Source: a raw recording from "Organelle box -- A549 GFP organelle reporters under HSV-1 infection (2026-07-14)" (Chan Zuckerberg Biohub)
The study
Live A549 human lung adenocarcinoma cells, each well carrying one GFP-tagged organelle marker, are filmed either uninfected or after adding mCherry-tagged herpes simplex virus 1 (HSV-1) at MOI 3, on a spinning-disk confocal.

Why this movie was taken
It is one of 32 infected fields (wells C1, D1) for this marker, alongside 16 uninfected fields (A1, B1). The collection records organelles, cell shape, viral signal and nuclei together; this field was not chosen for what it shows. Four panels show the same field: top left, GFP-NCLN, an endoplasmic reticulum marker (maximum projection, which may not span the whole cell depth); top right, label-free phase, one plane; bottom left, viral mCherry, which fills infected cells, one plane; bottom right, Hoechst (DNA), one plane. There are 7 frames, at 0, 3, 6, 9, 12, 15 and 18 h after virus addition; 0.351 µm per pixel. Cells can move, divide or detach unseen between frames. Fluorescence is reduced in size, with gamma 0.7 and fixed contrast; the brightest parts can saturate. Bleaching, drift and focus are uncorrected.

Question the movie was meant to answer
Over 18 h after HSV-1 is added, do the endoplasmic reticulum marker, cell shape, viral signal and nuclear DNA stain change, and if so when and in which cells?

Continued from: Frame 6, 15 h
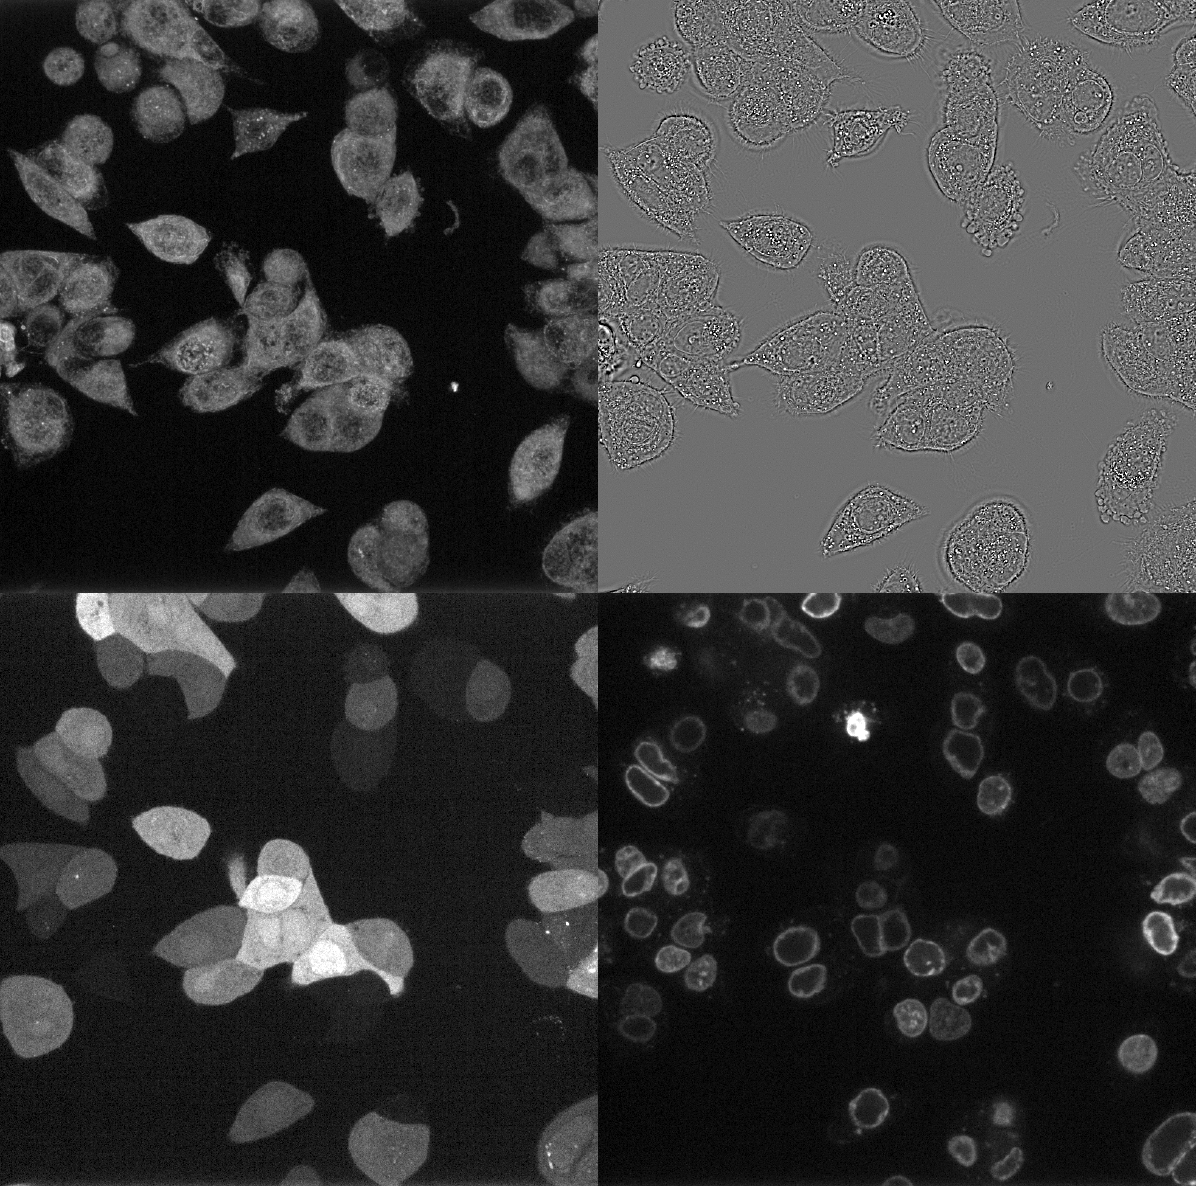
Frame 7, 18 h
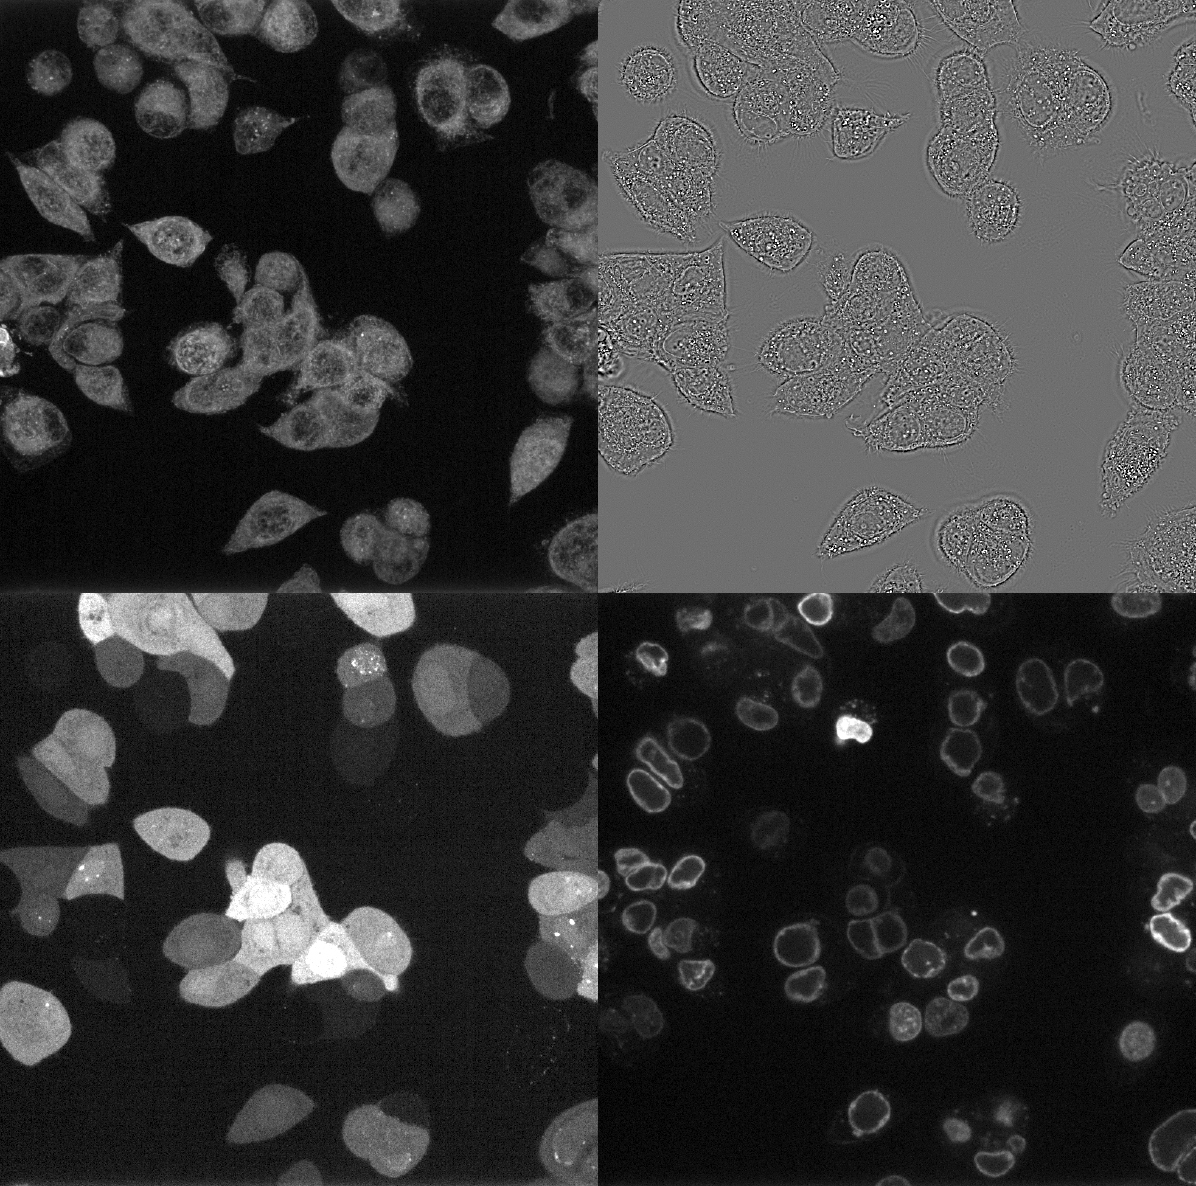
Late infection is still catching up cell by cell at 18 h, now covering about 85% of the NCLN-labelled area. The large upper-right cell has gone from barely visible to clearly mCherry-positive, exceeding its earlier-positive neighbour. This follows its nuclear hollowing at 15 h, so chromatin displacement preceded strong reporter accumulation in this cell. The lower cell of the vertical chain shows the same uncoupling: hollow since 12 h, it remains only faintly positive. The brightest early expressors change less, although saturation may hide further increases.

The round cell atop the chain has brightened, its nucleus has hollowed further, and mCherry puncta fill the nuclear outline. Puncta are also more prominent in cells at both side islands, perhaps viral protein assemblies.

The isolated spindle cell keeps a filled nucleus and no cytoplasmic mCherry, but mCherry puncta now dot both its margins, extending the arc seen at 15 h. More viral particles or debris are probably collecting on a cell that is not visibly expressing viral genes. Its ER outline is smoother, so its blebs did not signal committed death. The blebbed cell below the chain has rounded, with a smaller, dimmer-centred nucleus. Its DNA-stained specks were already present at 12 h and do not establish death, so late infection remains possible. NCLN stays granular, without consistent ER collapse.

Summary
HSV-1 delivers its DNA to the nucleus and expresses genes in a cascade, while replication compartments displace host chromatin. No A549 cell was clearly mCherry-positive at 0 or 3 h. The positive share of the NCLN-labelled area was about 12% at 6 h, 37% at 9 h, 63% at 12 h, 77% at 15 h and 85% at 18 h. DNA-stained nuclei changed from filled, textured ovals to rims around dark interiors, with one candidate at 3 h, several at 6 h and most infected cells by 15 h. In one nucleus a single DNA-poor zone grew from about 8 µm wide at 9 h until DNA was mostly a rim by 15 h, consistent with an expanding replication compartment; gradual compartment enlargement with chromatin displacement is known in other HSV-1-infected cells (PMC6832731). Some cells rounded by 3 h and the population retracted mainly between 3 and 6 h; cell cover fell from 68% to 35% of the field by 18 h, though some cells respread. NCLN stayed a granular network that followed cell thickness, without consistent collapse. It dimmed about 40% within cells, including mCherry-negative ones. Death seemed plausible in only a few cells, mostly without clear mCherry.

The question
Largely yes. Viral signal and nuclear DNA change clearly and cell by cell; rimmed nuclei appear mainly in cells that are or become mCherry-positive. In three uninfected fields nuclei stayed mostly filled, mitotic figures appeared, and cell cover rose (43 to 67%, 54 to 82%, 73 to 92%), whereas two other infected fields lost cover as this one did. Retraction is therefore associated with adding virus, although mCherry-negative cells share it, so direct infection and a response to the inoculum are not separated. NCLN also dims 22–28% in uninfected fields, so much of the loss is probably bleaching or a general change; the excess in infected fields (42–44% over 18 h in the two complete series) is suggestive, because cell thickness also changes. ER texture shows no infection-specific reorganisation at this resolution. Some weakly positive or negative cells keep filled nuclei at 18 h. Few wells and 3 h sampling limit timing and cell identity.

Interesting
1. Nuclear hollowing can precede mCherry. A rounded cell cupped by a positive neighbour had marginated chromatin at 9 h with mCherry at background, then was positive at 12 h. The lower chain cell was hollow at 12 h yet stayed faint through 18 h. Chromatin may report infection earlier than this reporter. Confidence is moderate, because focus affects both signals. Test with frequent z-stacks, ICP8 staining and a viral polymerase inhibitor.

2. Rounding can reverse during infection. The isolated spindle cell near the lower edge rounded by 6 h, when mCherry was faint, then respread by 9 h and stayed elongated through 18 h with a rimmed nucleus. Early adhesion loss may therefore be a temporary response. Confidence in the shape change is high; its cause is unknown. Test with adhesion and actin reporters, mock medium and inactivated virus.

3. mCherry puncta probably have more than one origin. In the large lower-edge cell they persisted from 9 to 18 h and came to line the DNA rim; in the upper chain cell they filled the nuclear outline at 18 h. By contrast, at 15–18 h puncta dotted the margins of a spindle cell with a filled nucleus and no cytoplasmic mCherry, probably particles or debris from neighbours on its surface. The 9 h bright body left view together with its nucleus, so its fate is unknown. Confidence is high in the positions but low in identity. Test with z-stacks, capsid and lysosome markers, surface washing and correlative electron microscopy.

